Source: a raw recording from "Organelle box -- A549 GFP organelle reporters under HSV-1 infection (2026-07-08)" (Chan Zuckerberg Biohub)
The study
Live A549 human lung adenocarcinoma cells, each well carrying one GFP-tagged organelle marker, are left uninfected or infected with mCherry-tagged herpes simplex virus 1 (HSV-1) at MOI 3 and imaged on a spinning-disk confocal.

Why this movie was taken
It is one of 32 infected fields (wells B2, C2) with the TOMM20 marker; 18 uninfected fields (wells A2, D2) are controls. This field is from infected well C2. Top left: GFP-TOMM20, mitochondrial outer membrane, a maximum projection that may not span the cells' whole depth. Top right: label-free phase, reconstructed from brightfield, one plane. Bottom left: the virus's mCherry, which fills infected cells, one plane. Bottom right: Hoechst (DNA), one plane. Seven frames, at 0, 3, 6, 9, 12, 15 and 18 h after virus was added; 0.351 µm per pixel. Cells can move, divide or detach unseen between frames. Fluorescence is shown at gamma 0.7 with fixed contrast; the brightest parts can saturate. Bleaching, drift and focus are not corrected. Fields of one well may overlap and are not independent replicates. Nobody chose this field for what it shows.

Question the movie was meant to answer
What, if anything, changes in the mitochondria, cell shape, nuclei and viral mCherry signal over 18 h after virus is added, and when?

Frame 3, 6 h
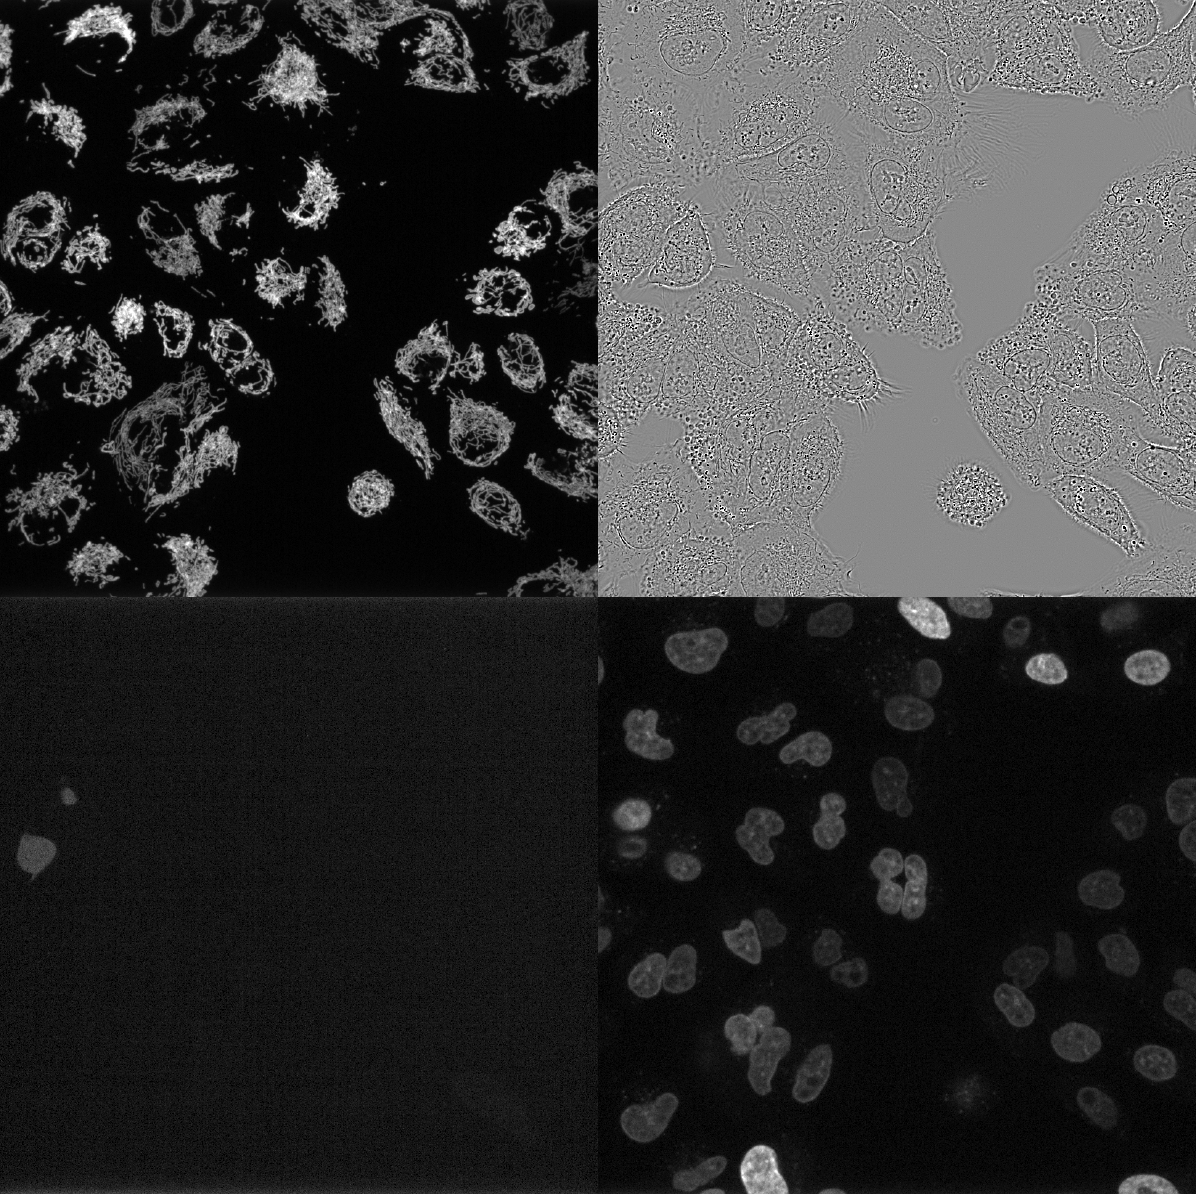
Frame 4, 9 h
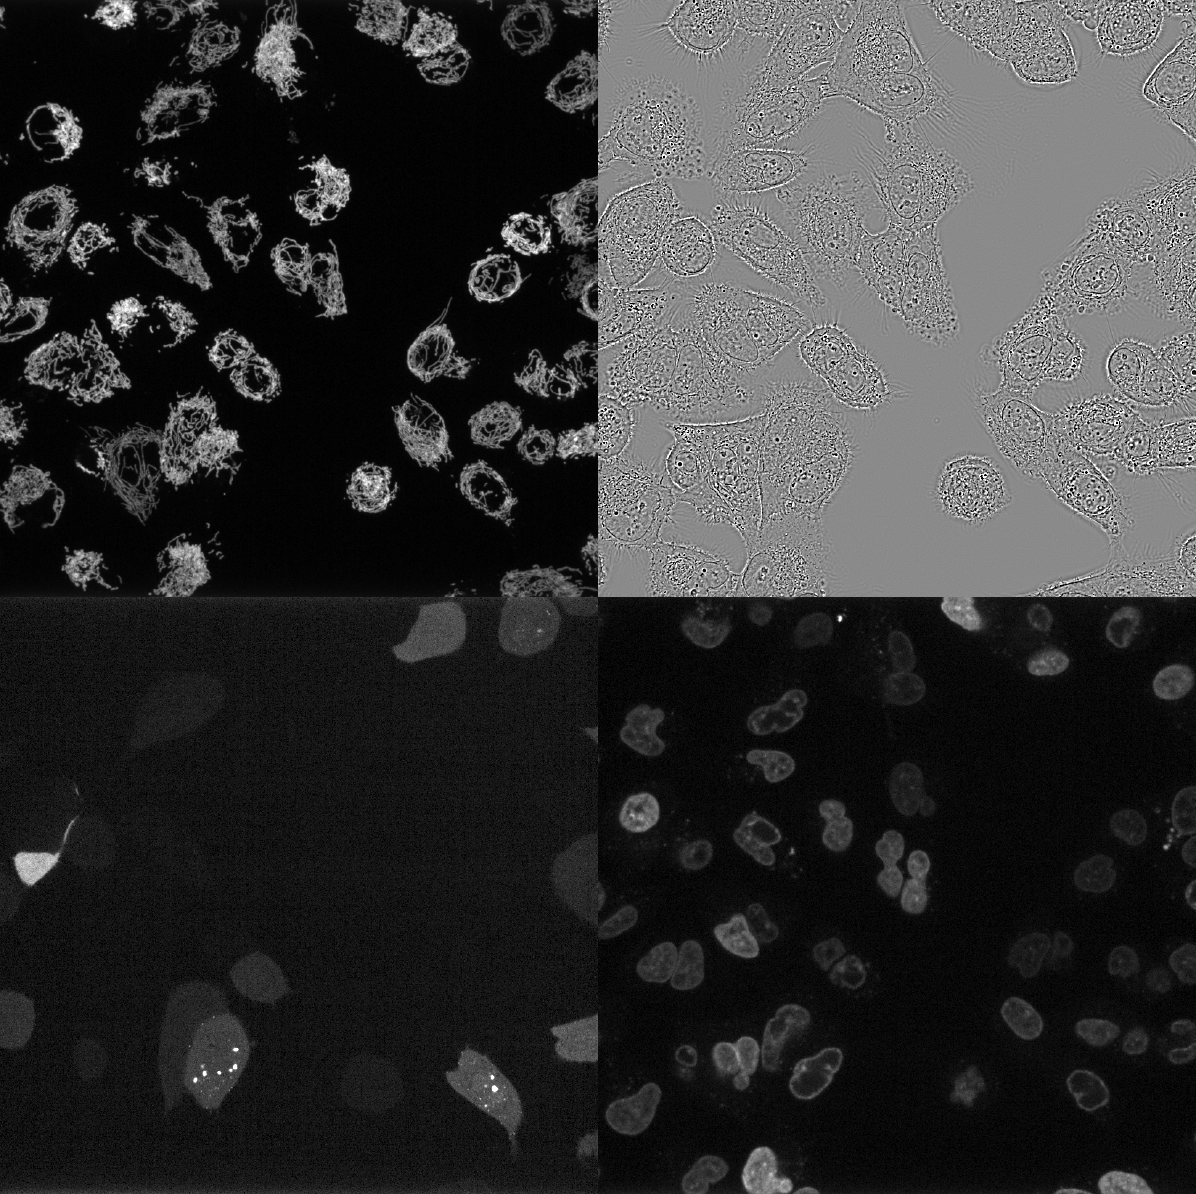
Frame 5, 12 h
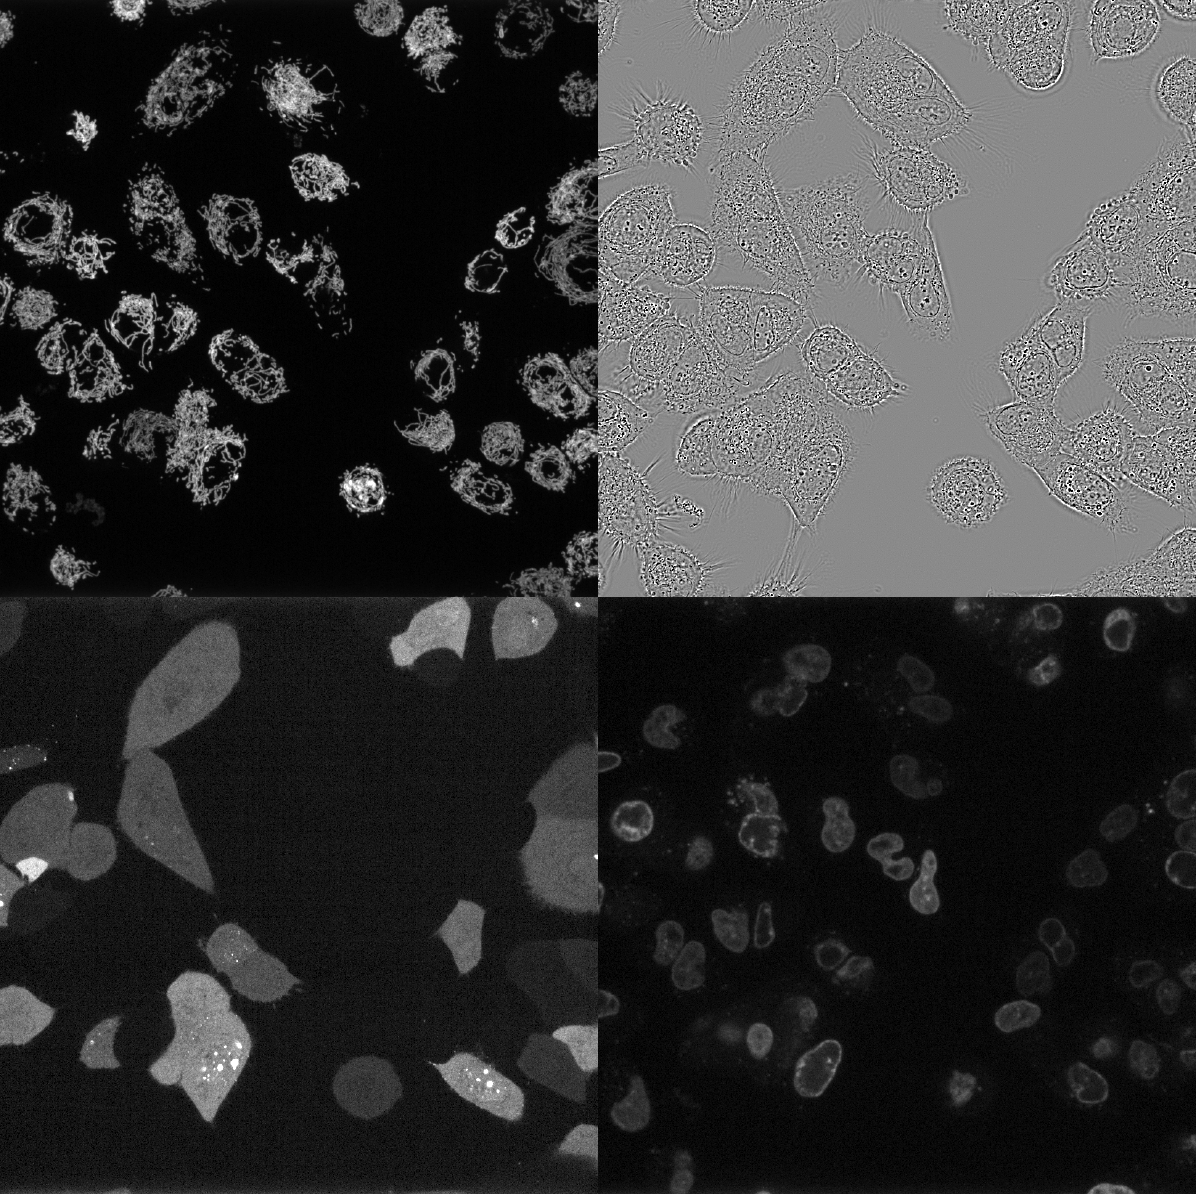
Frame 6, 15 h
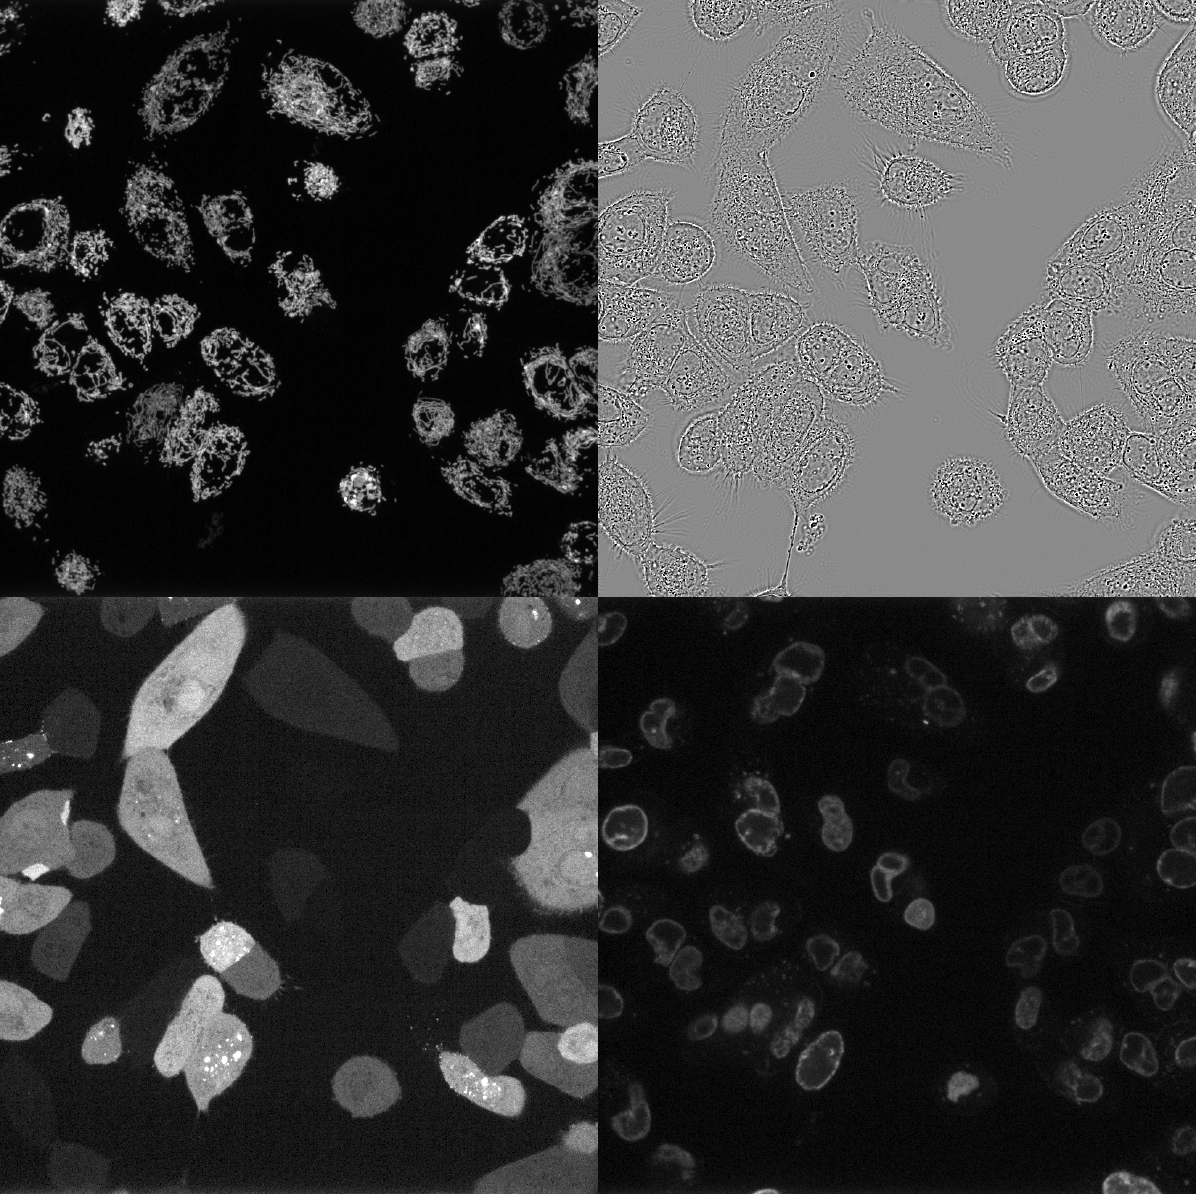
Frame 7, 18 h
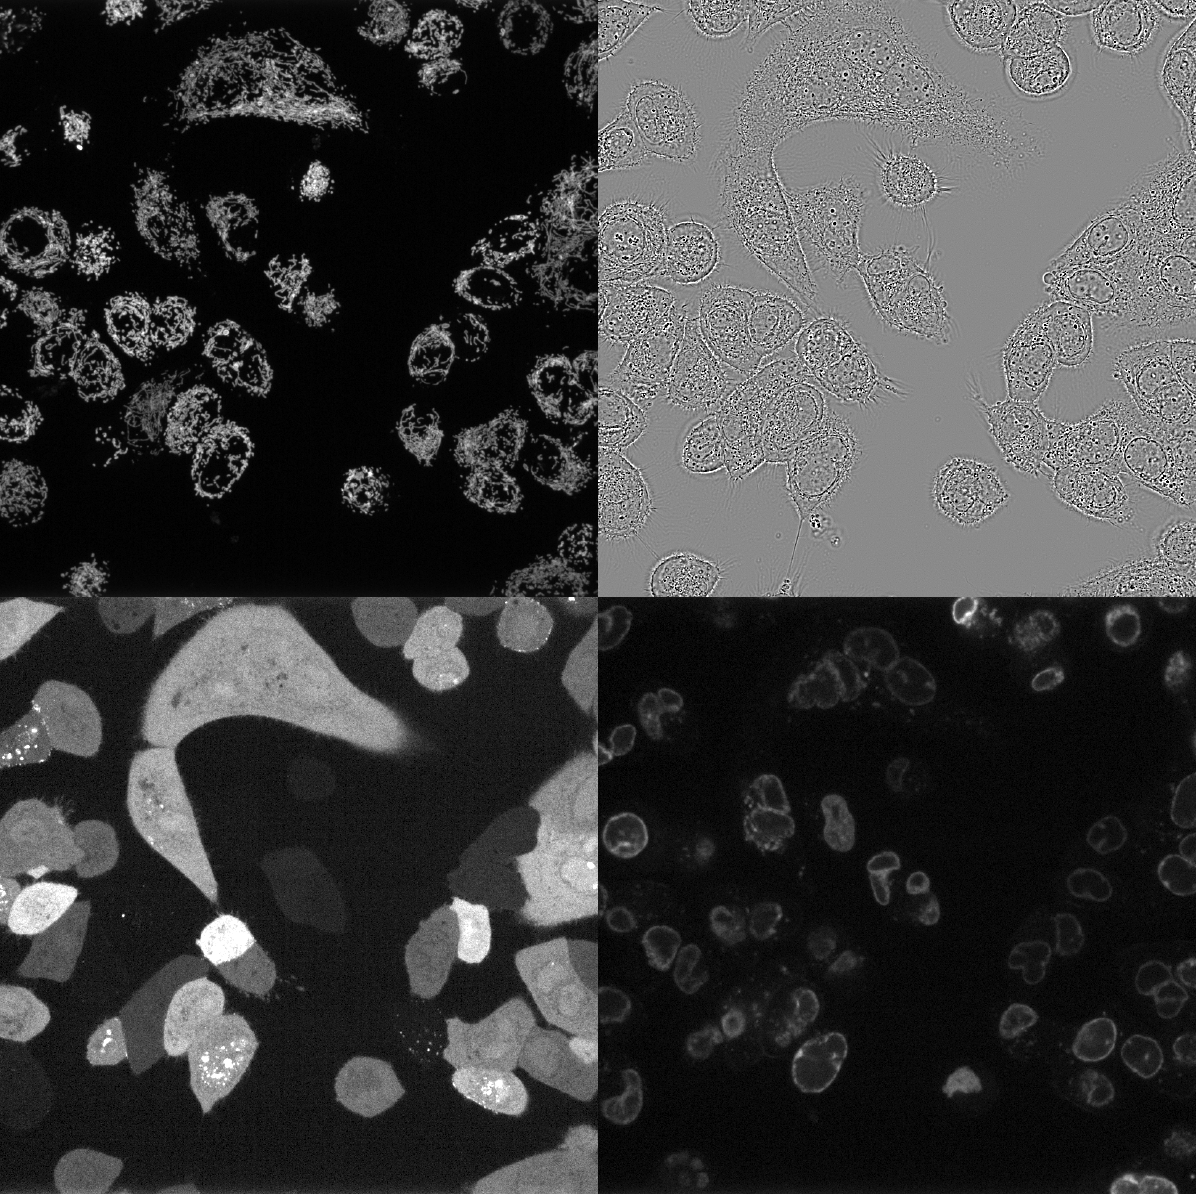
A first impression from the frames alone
A four-nucleus body keeps almost the full mCherry level of its bright parent after taking in a dim neighbour. Seen: at 15 h a bright binucleate body lies beside a large, much dimmer one. At 18 h a single crescent has nearly even mCherry close to the bright parent's level. Inference: simple mixing should have diluted mCherry, so either production kept pace, the joint cell became thicker or smaller in volume, or the dim cell's own expression rose quickly. A newcomer's nuclei and ribosomes exposed to viral tegument and transactivators could be recruited into viral expression, making fusion a fast way to spread infection without virions.

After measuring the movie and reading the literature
Merged infected cells stay bright; boost unproven
In one event, a bright herpes-infected cell seemed to merge with a dimmer infected neighbour and the joint body kept about four fifths of the bright cell's red viral signal, a gain at the high end of, but not beyond, what unmerged cells showed.

First, what could not be tested: the opening between the cells was not filmed, mCherry is one plane, and no viral protein was stained in any nucleus. The claim rests on one event.

Between 15 and 18 h a bright infected body and a slightly larger, far dimmer neighbour are replaced by one crescent. mCherry along it is flat within about 5%, and all four nuclear sites hold 463-494 units, although the dim body's nuclei held 48 three hours earlier. No phase border is left. Area is 1.13 times and mitochondrial GFP 1.05 times the sum of the two bodies, so both cells are present. Cell fusion is the best reading, but inferred.

Nearly full brightness is generous: the core is about 82% of the parent's, and the display gamma flatters it. It is still about 1.6 times what mixing alone predicts; summed plane signal rose from 5.45e6 to 9.65-9.82e6. New mCherry, or a change in how much of the body lies in the plane, is needed.

Was this more than ordinary growth? Unfused bright cells (n=8) grew 1.13-1.38-fold and dim ones (n=9) 1.08-8.47-fold. Of 72 combinations applied to the two bodies, 8 reach 9.65e6. The event is high but within range. Some measurements lean the other way: only 1 of 27 combinations reaches it when bright controls are size-matched, and the touching lower-left cell grew only 1.15-fold, which would require the dim half to grow 8.7-fold or more, beyond any dim control. Dim controls were all smaller than the dim body. So ordinary growth is sufficient at its upper end, and a boost is neither shown nor excluded.

The dim cell was no naive target: mCherry was 1.2 at 9 h, 4.5 at 12 h and about 42 at 15 h, with rimmed nuclei already. Staggered onset of more than 3 h between HSV-1-infected cells is published (PMC5671993).

A nearby pair reached equal brightness (465 and 225 to 470 and 489) while keeping its border and separate mitochondria; equal brightness alone is therefore not proof of fusion.

One more clear joining was seen in three other infected movies: B2_4, 9 to 12 h. Its sum rose about 7.7-fold over the main parent's sum (the faint partner's sum was not measured), within 3.2-11.4-fold for five unfused cells starting at 33-59, counting from a check. Two uninfected fields showed none by eye.

Nearest published work is bulk protein transfer by alphaherpesvirus-linked fusion (PMC4431828); HSV-1 syncytia are also known (PMC5962101). What is left is one live signal budget, with recruitment of newcomer nuclei untested.

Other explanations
1) Fusion speeds expression in the newcomer. For: sum 1.77-1.80x the 15 h total, in the top 10-11% of unfused combinations, top 1 of 27 when bright cells are size-matched. Against: still within the range; newcomer already infected and rising about tenfold from 12 to 15 h; untested for any viral nuclear protein. About 12%. 2) No fusion, the dim cell caught up alone. For: a pair in this field went from core 465 and 225 to 470 and 489 while phase border and separate mitochondria remained, so equal brightness alone is not proof. Against: a tenfold rise would exceed all 41 tracked cells (largest 8.47x), and phase, outline and nuclei are joined. About 6%. 3) Bright cell spreading over the other. Against: all four nuclear sites filled in one plane, no inner edge, area and GFP near the sum of both. About 3%. 4) Thickness, focus or volume change: one mCherry plane and a reshaped body could have produced part of the apparent gain; not excluded, and does not explain evenness. 5) Display gamma exaggerates equality; saturation excluded.

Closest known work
Nearest: PMC4431828 (opened, passages): varicella-zoster-infected cells fuse with neurons and pass viral and cellular proteins in bulk, without new protein synthesis; similar transfer after cell-associated HSV-1. Same: content mixing linked to alphaherpesvirus fusion. Differs: neurons and axons; no budget of signal between two infected A549 cells. PMC5962101 (opened, passages): HSV-1 syncytia in Vero cells (three or more nuclei); in its wild-type KOS test only salubrinal-treated cells formed them; fixed counts, no kinetics. PMC5671993 (opened, passages): HSV-1 mCherry onset differs by more than 3 h between cells; explains bright and dim neighbours; no fusion analysis in passages read. PMC13556964 (opened, passages): review of syncytium-forming HSV-1. PMC7767094 (not opened, abstract only): virus-mediated fusion merges cytoplasm. Left as new: only a live signal budget for one apparent fusion; I found no paper testing whether fusion speeds HSV-1 expression in newcomer nuclei.

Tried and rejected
First fused mask (sum 10.26e6) included a neighbour and was replaced; the GFP ratio of about 1.2 from it was replaced by 1.05 (whole-field GFP 18/15 h was 0.94). First null wrongly included the already joined B2_4 body and a two-body label; the cleaned null is used. With 9.8-10.2e6 the first null gave P down to 0.03. Top-right pair rejected as fusion. Lower-right pair (109 to 377 in the dim cell) and B2_9 pair are ambiguous. Threshold nuclear areas merged touching nuclei and were not used. Tracking keeps cells with area ratio 0.75-1.33 and little movement, so favours small, steady cells.

